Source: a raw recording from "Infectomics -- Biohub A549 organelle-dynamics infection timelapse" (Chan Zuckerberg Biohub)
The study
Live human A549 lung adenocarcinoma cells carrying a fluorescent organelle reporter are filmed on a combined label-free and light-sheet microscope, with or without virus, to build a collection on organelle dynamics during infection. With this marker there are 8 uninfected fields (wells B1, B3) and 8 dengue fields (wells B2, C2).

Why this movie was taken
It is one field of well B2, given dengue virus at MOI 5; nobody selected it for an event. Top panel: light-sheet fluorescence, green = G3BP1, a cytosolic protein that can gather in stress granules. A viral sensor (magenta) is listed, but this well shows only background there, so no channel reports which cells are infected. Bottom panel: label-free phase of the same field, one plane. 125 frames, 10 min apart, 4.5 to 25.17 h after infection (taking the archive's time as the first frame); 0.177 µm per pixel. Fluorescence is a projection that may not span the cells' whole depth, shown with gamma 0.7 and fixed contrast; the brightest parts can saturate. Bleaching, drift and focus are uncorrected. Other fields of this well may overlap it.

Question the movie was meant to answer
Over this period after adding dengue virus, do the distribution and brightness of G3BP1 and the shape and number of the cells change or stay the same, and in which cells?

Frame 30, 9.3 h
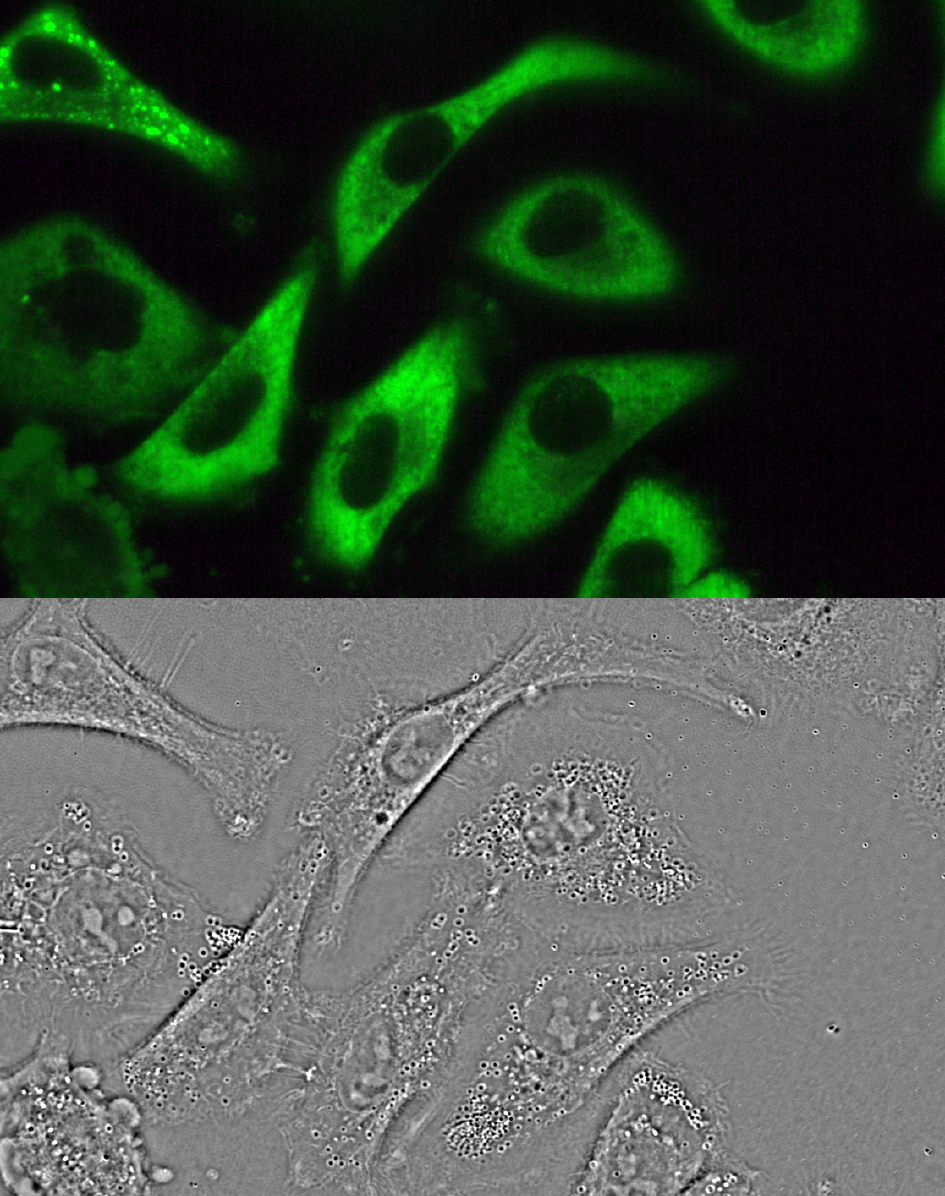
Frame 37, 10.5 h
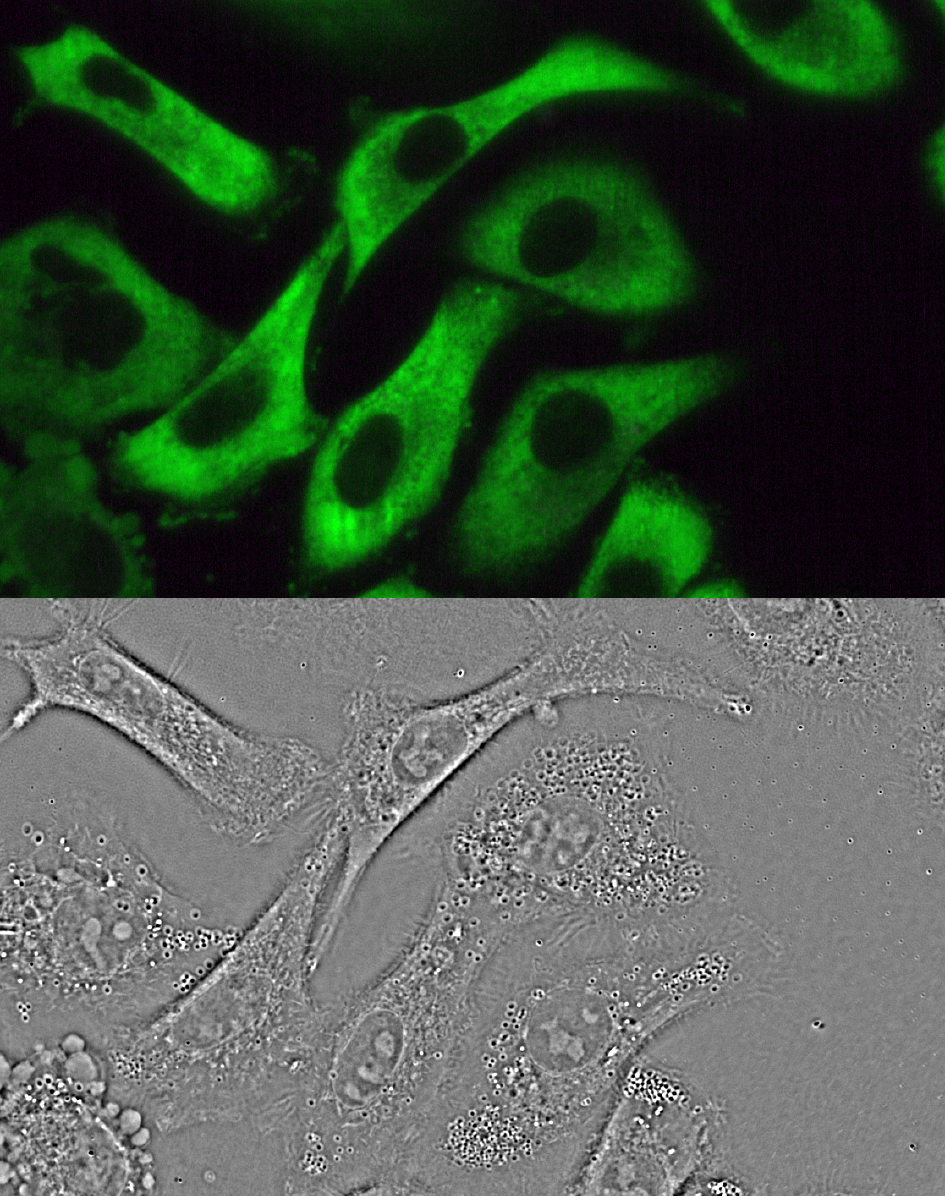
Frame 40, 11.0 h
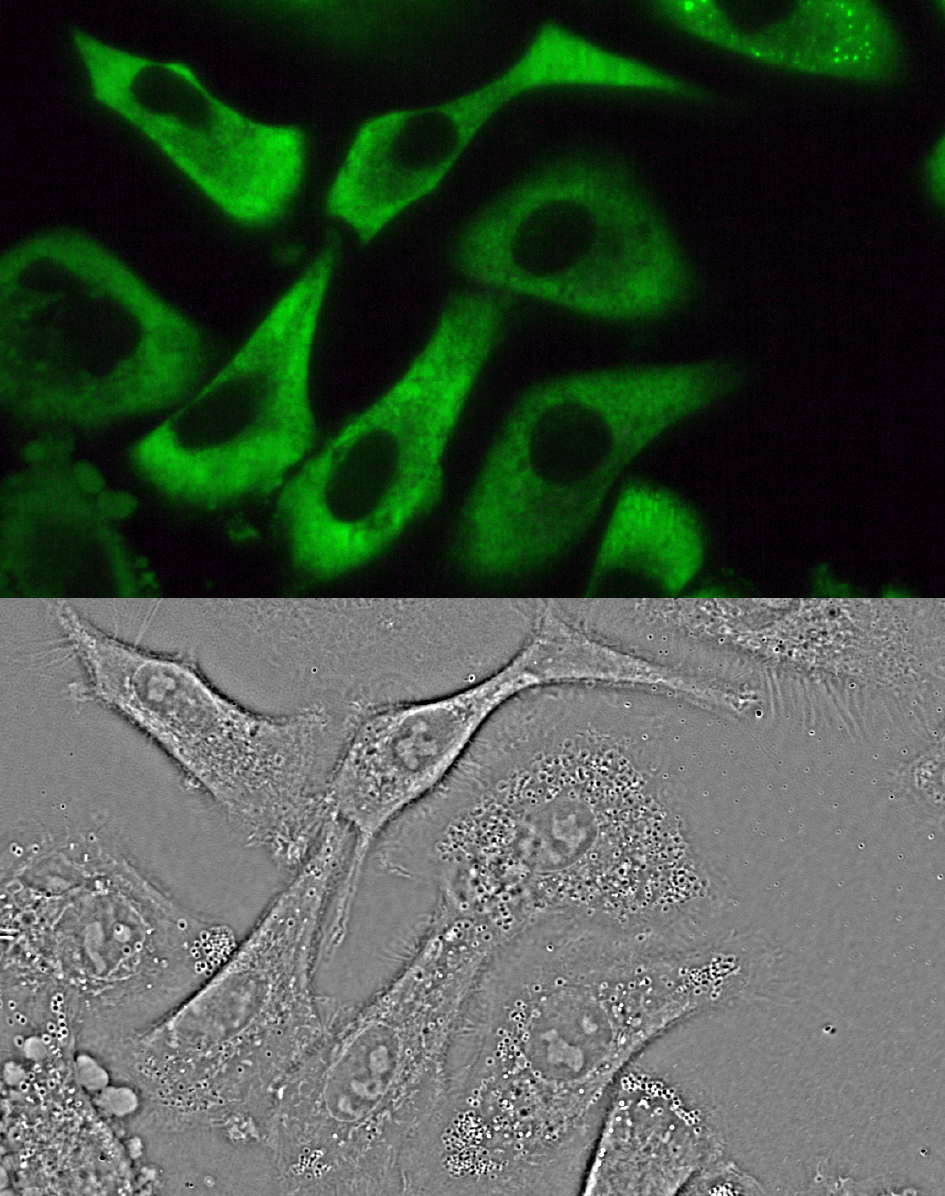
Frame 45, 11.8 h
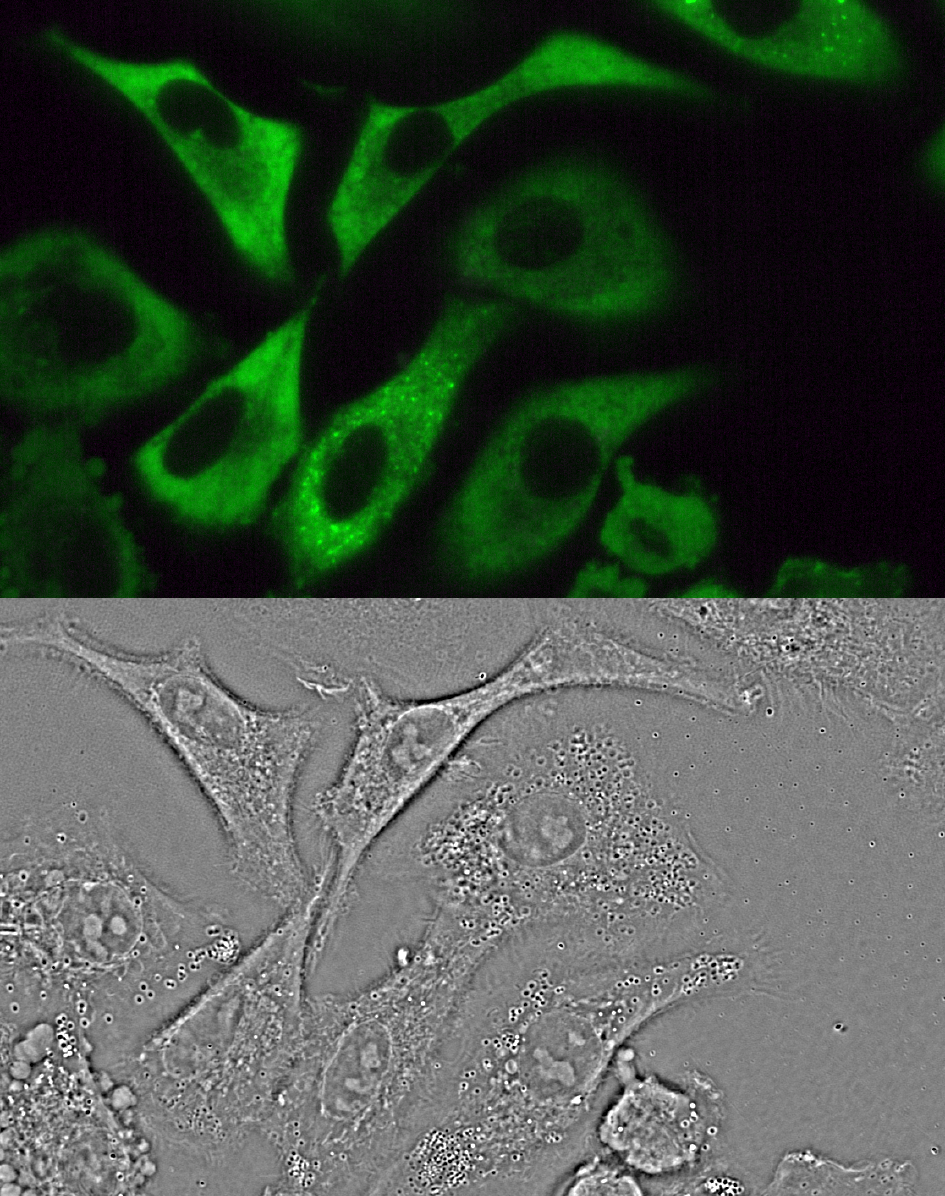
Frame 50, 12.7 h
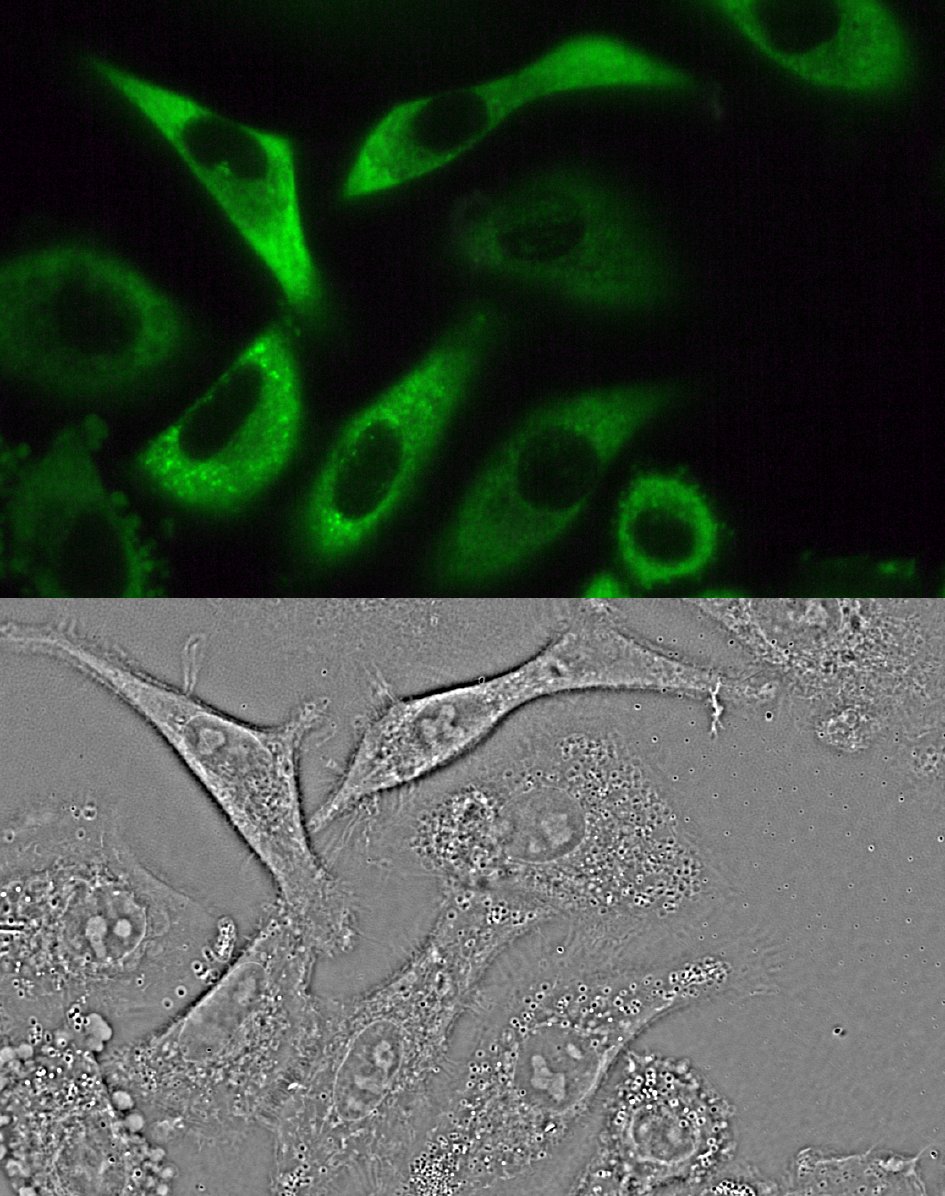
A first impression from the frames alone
Single cells cycle through repeated G3BP1 condensation and dissolution hours apart in a dengue-exposed well. Seen: the upper-left cell forms many foci from about 9.0 h, is smooth by 10.5 h and forms foci again from 14.5 h until its collapse. The left younger sister does so from 12.5 to about 16.3 h and again from 22.0 h. Neighbours are out of phase, so light, temperature or medium cannot set the timing for the whole field. Known: stress granule oscillation is described for hepatitis C infection with interferon, and flaviviruses are often reported to suppress granules, so cycling here is not the simple expectation. Inference: PKR-eIF2α activation opposed by GADD34 feedback may reset each cell. Infection is unmarked.

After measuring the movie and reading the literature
Stress-protein clumps come and go in dengue-exposed cells
In wells given dengue virus, a few lung cells gathered a stress-response protein into clumps, lost the visible clumps, and formed them again hours later, while no such clumps were seen in three fields of one uninfected well; whether the clumping cells were infected is unknown.

Infected cells often halt protein synthesis, and stalled messenger RNA gathers with G3BP1 in stress granules. Can one cell do this more than once? What could not be tested comes first: no channel shows which cells are infected, no second granule marker was filmed, and PKR, GADD34 and translation were not measured.

Seen: the upper-left cell is smooth to frame 27, full of foci at 29-35, smooth at about 36-61 and full again at 62. In another field of well B2 a cell is positive at about 68-74, smooth at 78-90 and positive at 94-102. A third cell, in the other dengue well, shows the pattern in sparse frames and counts. These are 3 of 37 nucleus tracks. The reader's other cells are weaker: the left sister's second set is visible but not resolved by counting, the right sister has one convincing episode, and the upper older sister never clears fully.

A smoothed peak of at least 10 foci occurred in 12 of 37 tracks in three dengue fields and 0 of 20 in two uninfected fields. The cut-off was set afterwards, tracks are fragments and at least one of the 12 is probably a false count. A third uninfected field shows none by eye. All controls come from one well. This favours a link with the dengue wells; it is not replicated proof.

Could the imaging make it? The fluorescence is a projection that may miss part of the cell's depth, so 'smooth' means no foci in the imaged depth, and a 10 min interval can miss short events. Projection and gamma cannot create opposite changes in neighbours in the same frame (frames 46 and 52). But the second main onset, at frame 62, follows a brightness step at 61, and the cell measured about twice as bright as at 58. It was still smooth at 61.

The reader's argument that timing cannot be field-wide is only partly right. Several onsets in three fields and two wells fall near frames 59-62; others, at 25, 28, 45, 50 and 68, do not. A shared nudge on stressed cells stays open.

The best explanation, by inference, is the published response in which PKR drives granules and GADD34 reverses them. The nearest paper opened says dengue-infected Huh7 cells showed few sporadically oscillating granules, though its own fixed cells showed none. A review describes such cycling for several RNA viruses. The original paper could not be opened. What remains new is A549 cells and an early start in a few cells. Antigen staining of the same cells, PKR knockout and the second control well would decide.

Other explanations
1. Shared trigger on sensitised cells (about 20% for part of the onsets). For: onsets near frames 59-62 in three dengue fields and two wells (main lower-right older sister 60, main upper-left 62, C2 left cell 59-60; strong-focus field counts rise about then in all three), with a brightness step at frame 61 in main and in an uninfected field (0.106 to 0.136; 0.124 to 0.171). This counts against the reader's claim that nothing field-wide can set timing. Against: other onsets at about frames 25, 28, 45, 50 and 68; neighbours in opposite states at frame 52; no foci in uninfected cells at 58-65. Clustering was not tested statistically.
2. Focus, brightness or limited projection depth (about 5% for the two closely followed cells; about 25% for the older sister's gap): the second main onset coincides with brighter frames, but the cell is smooth at 61 and full of foci at 62; neighbours do not change together.
3. Pre-death stress rather than a resetting response (about 15% for second sets): the left sister dies soon after, and the B2_000000 lower cell is blebbing by frame 105. Earlier sets cleared and the cells lived on for hours.
4. Bystander (paracrine) granules in uninfected cells (about 15%): not separable without antigen staining; such structures are reported for another virus (PMC8976915, abstract only).
5. Well difference unrelated to virus (about 15%): controls come from one well, virus fields from two.
6. Reporter overexpression alone (under 5%): bright uninfected cells stay smooth.

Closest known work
Nearest opened: PMC5225315 (Roth et al. 2017; passages). It states that the laboratory's 2012 work found that 'infection of Huh7 cells with DENV induced few sporadically oscillating SGs', yet its own fixed DENV-infected Huh7 cells stained for eIF3B showed none. Same: dengue with granules that come and go. Different: Huh7 liver cells; A549 was used there for polysome profiles, and no A549 granule time course appeared in the passages read. Left as new: the same behaviour in a few A549 cells, from about 8.5-9 h.
PMC7552005 (review; passages opened): granule cycles driven by PKR against GADD34 in hepatitis C infection, 'widely observed' with RNA viruses including Newcastle disease and Sendai virus. Same phenomenon and proposed mechanism, other viruses.
PMC3873964 (Ruggieri et al. 2012, the original): tried, not in the open collection; known only through the two above.
PMC10653888 (not opened, abstract): dengue and Zika eIF2alpha phosphorylation peaks at 24 h and depends on PKR, not type I interferon; no cycling in the abstract.
PMC6613768 (not opened, abstract): flaviviruses limit granules, the opposite expectation.
PMC8857493 (not opened, abstract): a flavivirus uses VCP to induce granule disassembly, another possible cause of dissolution.

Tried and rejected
A low-threshold field count was dominated by texture and dead blebbing cells and did not separate dengue from uninfected fields; it even peaked near frame 61 in an uninfected field. Stricter contrast and nucleus-linked tracks replaced it. One foci script printed nothing. Automatic tracks break often, so repeats were checked by eye. In the uninfected third field (B1_001000) the stricter field count is flat but not zero (8-22 at >0.6), the texture floor of the method. Rising counts late in uninfected B1_001001 come from a blebbing cell. Focus loss near frames 73-75 as the cause of the B2_000000 cell's clearing was rejected: foci are absent at 78-90 with focus restored. No period was estimated.

